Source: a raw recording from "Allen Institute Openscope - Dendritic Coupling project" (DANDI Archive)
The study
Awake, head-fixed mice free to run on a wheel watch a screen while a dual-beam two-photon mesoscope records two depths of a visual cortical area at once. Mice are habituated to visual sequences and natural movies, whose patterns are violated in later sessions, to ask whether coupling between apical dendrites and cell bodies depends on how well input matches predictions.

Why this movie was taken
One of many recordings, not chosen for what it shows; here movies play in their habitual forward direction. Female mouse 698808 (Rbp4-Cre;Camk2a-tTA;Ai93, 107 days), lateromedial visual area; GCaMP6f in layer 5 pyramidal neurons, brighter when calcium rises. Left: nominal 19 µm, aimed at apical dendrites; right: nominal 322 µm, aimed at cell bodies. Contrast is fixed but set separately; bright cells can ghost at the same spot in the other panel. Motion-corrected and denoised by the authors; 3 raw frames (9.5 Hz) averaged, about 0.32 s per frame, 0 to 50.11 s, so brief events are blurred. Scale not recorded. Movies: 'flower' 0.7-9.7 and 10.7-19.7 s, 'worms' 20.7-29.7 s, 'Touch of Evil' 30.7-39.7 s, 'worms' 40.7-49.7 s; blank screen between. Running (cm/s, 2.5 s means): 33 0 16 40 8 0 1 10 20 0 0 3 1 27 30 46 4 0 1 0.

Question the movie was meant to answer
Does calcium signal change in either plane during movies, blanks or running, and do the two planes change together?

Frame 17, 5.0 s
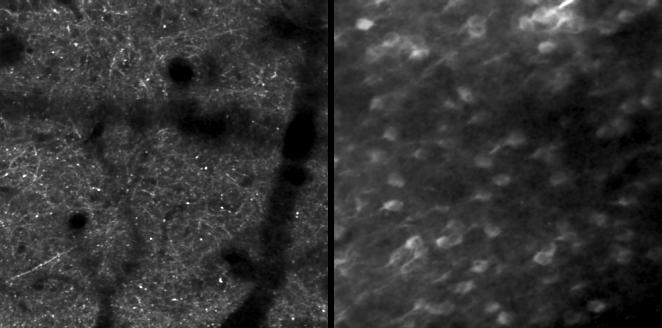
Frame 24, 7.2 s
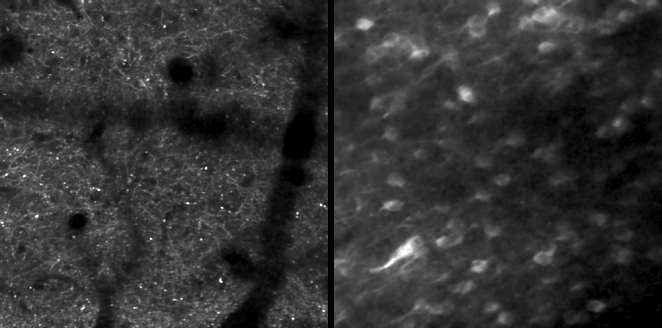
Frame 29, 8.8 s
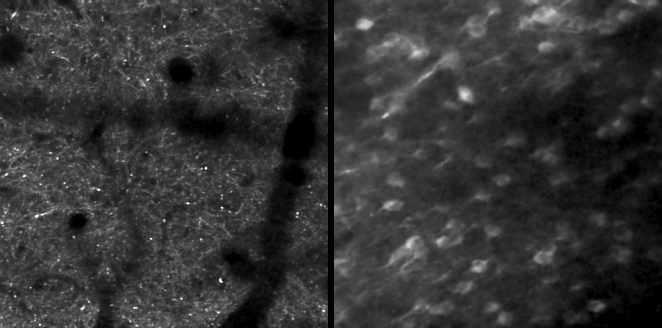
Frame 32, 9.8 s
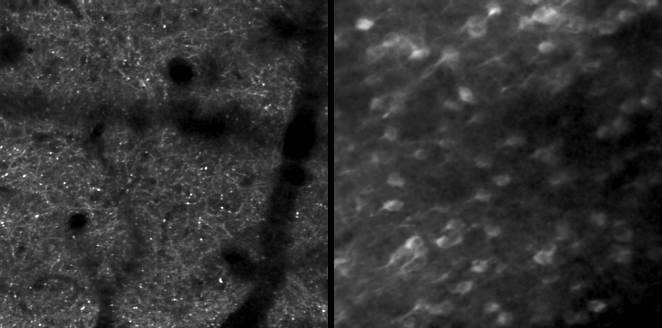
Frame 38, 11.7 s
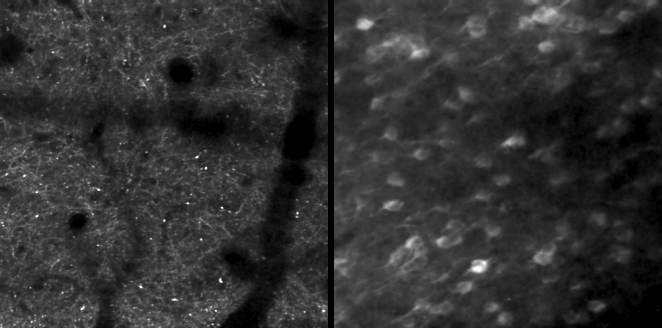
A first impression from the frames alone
A tuft branch set and a thick deep process light together three times out of three, two of them at rest. Seen: the branches and the deep process rise and peak together at 4.7-5.0, 14.8-15.1 and 24.6-24.9 s, at different positions in the two panels, so a same-spot ghost does not explain it. Known: back-propagating spikes or dendritic calcium spikes can fill trunk and tuft together. Inference: this is probably one neuron whose soma lies outside the field, giving a repeated coupling readout in a single cell. Each event falls about 4 s into a movie, but in two different movies, so the stimulus link is weak.

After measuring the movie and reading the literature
One neuron's top and deep branches light together
In a mouse watching films, a deep nerve-cell process and a scattered set of surface branches brightened together in 3 of 3 large events, and the same process with about half of those branches lit together in a recording made 21 days earlier.

Missing first: no z-stack joins the process to the branches, and only 480 of 37462 raw frames were available. That this is one neuron is therefore inference.

Layer 5 pyramidal neurons send an apical dendrite to a tuft under the brain surface; this dataset asks how closely the two follow one another. In this movie a thick process at the top edge of the deep plane lights strongly three times, and in 3 of 3 a scattered set of upper-left surface branches lights in the same 0.32 s frame. The process is the only deep object common to all three events, far beyond shifted times. Branches chosen from the second event alone also predict the other two, though five of twelve patches do not belong or are weak. Motion, repeated frames and crosstalk do not explain it. Averaging three raw frames hides lags shorter than one frame.

The best support is a recording of the same mouse 21 days earlier. Its mean images predict how far the field moved; of all frames and displacements searched, the branch mask fits best at exactly that displacement, in a frame where the process is lit. Both strong process events there carry branches, but with 5 and 2 of 10 patches, and their common map is not beyond its null. The whole-recording correlation is 0.74, above every shift.

Two similarly tuned neurons are the main rival. After removing the mean response to each film, process and branches still vary together over ten presentations; 0.4 % of re-pairings match that. Shared input could still do so, hence 0.85 and not certainty.

Coupling is not strictly one-to-one. Both weak process events (frame 121; frame 63 of the earlier recording) lack the branches, and two single patches light without the process, at least one perhaps an overlapping fibre. In the later recording of this mouse an unidentified top-edge process lights without them.

The first reader is corrected on two points: all three events fall in near-zero running bins, and two are the same clip at the same moment. 'Flower' evokes the pair in 3 of 4 showings, but 'worms' did once in four and the later 'Touch of Evil' showing gave nothing, so stimulus locking is only suggestive.

Strong but asymmetric coupling is what Francioni and colleagues reported in V1 (PMC6974354), and movie-locked episodes over weeks are known in layer 2/3 (PMC8397750). No paper on this dataset was found. What is left is one LM example with a partial match across sessions. Mechanism and direction of spread are untested.

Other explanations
(1) Two neurons with the same tuning or shared input, about 0.12. For: both follow the film moments; no z-stack; incomplete recurrence of patches. Against: they co-vary across repeats of the same film (0.4 % of re-pairings as strong), although shared trial-to-trial input could also do this, and the pairing recurs 21 days earlier.
(2) Optical crosstalk between planes, below 0.01: positions differ and same-spot signal is small; crosstalk is detected by the same tools in rec_15983714.
(3) Population-wide or arousal burst, about 0.02. For: surface activity is at the 82nd-97th percentile in these frames. Against: only these objects are common to all three events.
(4) Motion, focus or running, below 0.01: shifts at most 0.1 px, near-zero running bins.
(5) Frame averaging, denoising or excerpting. Averaging 3 raw frames can make unequal onsets look simultaneous, so synchrony is claimed only to 0.32 s. Single planes are shown without depth projection, so no structures are summed. The authors' denoising could smear time, but it would not be expected to create matching signals at unlike positions in two planes (inference; its raw input was not available). The excerpt is 480 of 37462 raw frames, so 3 of 3 is a small sample.
(6) Chance, below 0.01 by the shift tests.

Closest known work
Nearest, opened by passages: PMC6974354 (Francioni 2019). Same: layer 5 neurons in awake mouse visual cortex, tuft transients shared between sibling branches, nearly all tuft events accompanied by somatic ones, small proximal events fading before the tuft, rare branch-specific events; coupling did not depend on stimulus or running. Differs: V1, identity by z-stack, gratings or darkness, semi-simultaneous planes. What is left as new: an LM example with natural movies and a partial match of the same process and branches over 21 days. No new principle.
PMC8397750 (Xia 2021; opened by passages). Same: neurons answer movies in brief episodes fixed in time over weeks with changing gain. Differs: V1 layer 2/3, no tuft-deep pairing in the passages read.
PMC10860604 (opened by passages). Same: branches and somata each tracked over days. Differs: not the same neurons.
Beaulieu-Laroche 2019: not opened, only as described in PMC6974354.
PMC11677229: abstract only; tuft-wide calcium spikes tracked during learning in barrel cortex.

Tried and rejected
Frames 60-61 as process events: a neighbouring soma. Patches at (253,84), (230,92) and (89,215), lit in event 2: not part of the set. 'No branch event without the process': withdrawn for single patches after per-patch traces, kept only for the whole set. General search for cells with two events: too permissive. Three-event search: one clear case in the main movie; in rec_15983714 most partners examined overlie the deep cell itself, i.e. crosstalk; one weak, unexamined hit in rec_15985669. A third session: in rec_15985773 an upper-left branch lights 7.2 s into 'Touch of Evil' (frame 58), but also at frames 106 and 137-138 with a different soma and with the lower branches dark, so probably another cell; not counted.

